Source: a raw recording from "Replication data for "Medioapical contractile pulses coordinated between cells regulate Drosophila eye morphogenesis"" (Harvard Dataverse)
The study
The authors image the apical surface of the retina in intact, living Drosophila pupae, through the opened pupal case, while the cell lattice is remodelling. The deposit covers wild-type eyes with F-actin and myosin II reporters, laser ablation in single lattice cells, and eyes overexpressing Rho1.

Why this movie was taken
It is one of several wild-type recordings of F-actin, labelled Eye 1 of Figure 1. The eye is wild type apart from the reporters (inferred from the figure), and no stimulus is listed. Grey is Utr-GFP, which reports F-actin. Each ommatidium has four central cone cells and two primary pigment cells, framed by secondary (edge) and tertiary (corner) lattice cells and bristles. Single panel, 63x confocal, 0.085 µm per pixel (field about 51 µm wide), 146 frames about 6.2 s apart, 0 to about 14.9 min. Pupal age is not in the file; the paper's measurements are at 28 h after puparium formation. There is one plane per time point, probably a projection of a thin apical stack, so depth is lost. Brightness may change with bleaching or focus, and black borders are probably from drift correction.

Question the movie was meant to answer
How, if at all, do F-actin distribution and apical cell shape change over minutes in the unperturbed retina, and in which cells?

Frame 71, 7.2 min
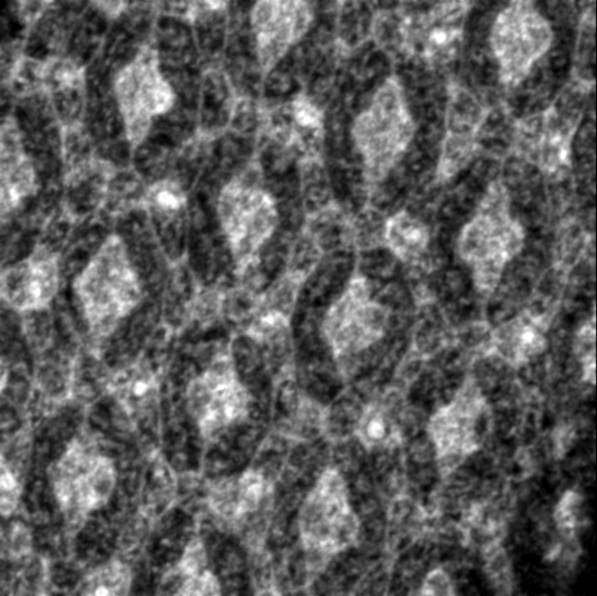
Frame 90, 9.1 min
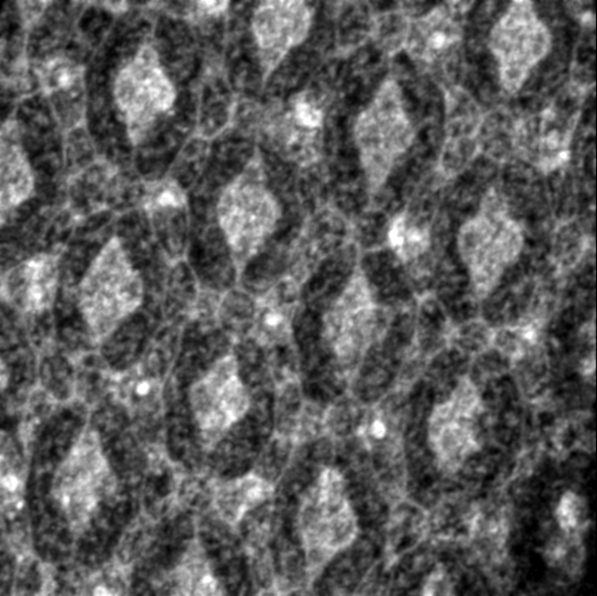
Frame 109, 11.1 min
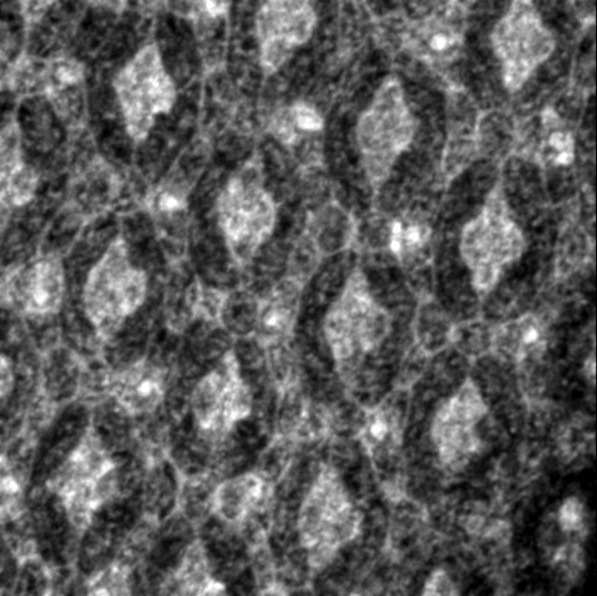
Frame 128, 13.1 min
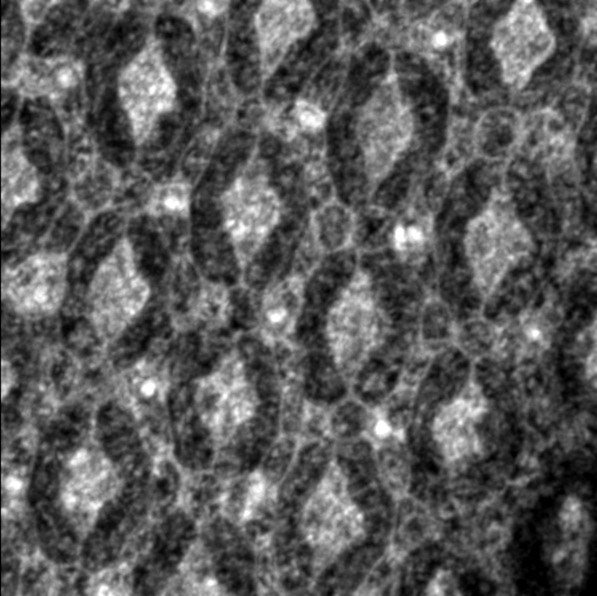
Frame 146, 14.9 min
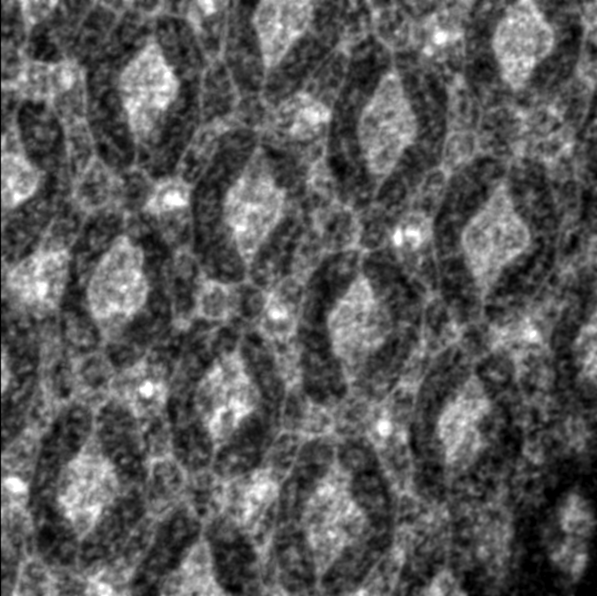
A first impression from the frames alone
A bristle organ's hazy actin patch condenses into two bright bodies lying side by side. Seen: early on this group is a broad hazy patch with no dominant spot. Near 7-7.6 min it looks like a rounded ring with a brighter part, and at 8-9 min like an intense crescent. From about 11 min it is a tight doublet that stays split to the end. Other bristle groups mostly end with one spot, and the notes do not describe this. Inference: actin may be packing into two bundles, the shaft and socket apices may be separating, or a ring may be seen edge-on at a nascent shaft. Caution: Utr-GFP cannot identify the cells, and an organ tilting through a thin stack could turn a ring into two spots.

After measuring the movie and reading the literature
Actin arc beside bristle spot shortens to dot
In one of 11 bristle organs followed in one living fly eye, an arc of actin appears beside an older actin spot, brightens and shortens over about seven minutes into a compact dot; what causes it was not tested.

What could not be tested comes first. The movie has one plane per time point and one actin reporter. Depth, cell outlines, myosin and cell identity are missing, so the cause of the event is open.

What is seen, in 1 of 11 bristle organs followed. An actin spot on the organ's right side is there from the first frame. By about frames 53-69 a thin arc outlines the opposite rim, and at 71-81 it flares. It then shortens from 3.5 to 1.4 um in just under seven minutes and ends as a compact body beside the old spot, with the peaks drawing closer from about 2.0-2.5 to 1.2 um. The first reader's two bodies are real, but nothing splits.

Is it more than noise? There is no splice or global sharpness step. The brightness step, 1.02, is the largest of 11 organs but only just above the strongest of 60 lattice positions, 1.00, and the organ was chosen for being striking.

What goes against contraction. The right spot brightens as well, and local sharpness shifts near onset. The organ outline falls to 6.1 um2 but had already dipped lower at frames 36-61. Summed left signal at its peak only matches the start. Late values are clipped. 

Could processing make it? Smoothing, fixed contrast and gamma cannot create an arc that shortens over 65 frames, though clipping inflates apparent solidity and my frame averaging smooths the outlines. A projection or thin stack could: a fixed structure tilting through it may change from arc to dot. This stays at about 30%.

Does it repeat? Not fully. In Eye 2, 1 of 11 organs looks similar, but its shortening is small, its bodies move apart, and the organ dims as the left body is lost. In Eye 3, 1 of 12 shows a fading crescent with a step below the null median. In 15 Rho1 organs, sampled coarsely, none is clear.

Best reading. Condensation in a contracting crescent-shaped apex is favoured, at about 40%, over tilt (30%) and a cell leaving the surface (20%). A socket cell is a suggestion from wing-margin bristles, whose socket crescents close to rings over hours (PMC7004564). What would be new is a single minute-scale event in an eye bristle organ. The source paper could not be read; its record concerns contractile pulses, so this is at most a new case of a known kind.

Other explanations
(1) Local tilt or depth change of a constant structure, about 30%. For: one plane or projection; left signal dips and returns; the right spot brightens and local sharpness changes near onset; in Eye 2 both bodies dim together. Against: no global sharpness step; the left body keeps shortening while the right one stays in view. Needs z-stacks; not excluded. 
(2) A cell leaving the surface (dying surplus lattice cell or lineage cell), about 20%. For: shortening to a dot; surplus interommatidial cells die in the pupal retina (a check abstracts). Against: Eye 1 ends with the dot still bright; no fragments or closure of neighbours could be resolved. The Eye 2 loss is weak support because the whole organ dims. 
(3) Two shaft bundles, or a nascent shaft seen edge-on, about 5%. Against: the bodies arise at different times and the left starts as an arc. Not tested with a shaft marker. 
(4) One patch splitting, or two joined apices separating: contradicted in Eye 1, where the right spot pre-exists and separation falls. 
Remaining 5%: other.

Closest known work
Nearest opened: PMC7004564 (passages read), wing-margin bristles. Same: a crescent (socket apex) beside the shaft at 24-28 h. Differs: closes to a ring over hours, from stages at 24, 28, 32 and 36 h; no minute-scale actin arc-to-dot in the passages read. Left as new: one minute-scale arc-to-dot event in an eye bristle organ, cell unknown. 
PMC10104782 (passages read): abdominal F-cell becomes crescent-shaped next to the socket at 58-62 h; later, different cell and tissue. 
PMC2885982 (passages read): four cells per eye bristle; bristle cells die in miR-263a mutants, no shaft or sheath apoptosis seen in controls at 35 h; no live actin in the passages read. 
PMC9233712 (search abstract only): notum cell extrusion; start not linked to actomyosin change. 
PMC7132776 (search abstract only): pulsed apical actomyosin in abdominal larval cells that then constrict; same type of behaviour, different tissue.

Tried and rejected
Angular kymographs in 33 organs show a clear onset here, but some tracks wander (e2_3 loses its spot), so no rate was taken. The step statistic scores drift and focus as well as events: e2_3 gives 1.57, organs D and H give 0.94 and 0.85 with peaks off the organ centre. Fixed-box neighbour controls are not usable as a focus test: the box over the neighbouring pigment cell rises from 0.67 to 0.96 near frame 75-90, probably because drift carried a cone group in, and another box falls. First zooms were centred too low. The 'one patch splits' reading was rejected. 'Bodies draw together' holds in Eye 1 only.

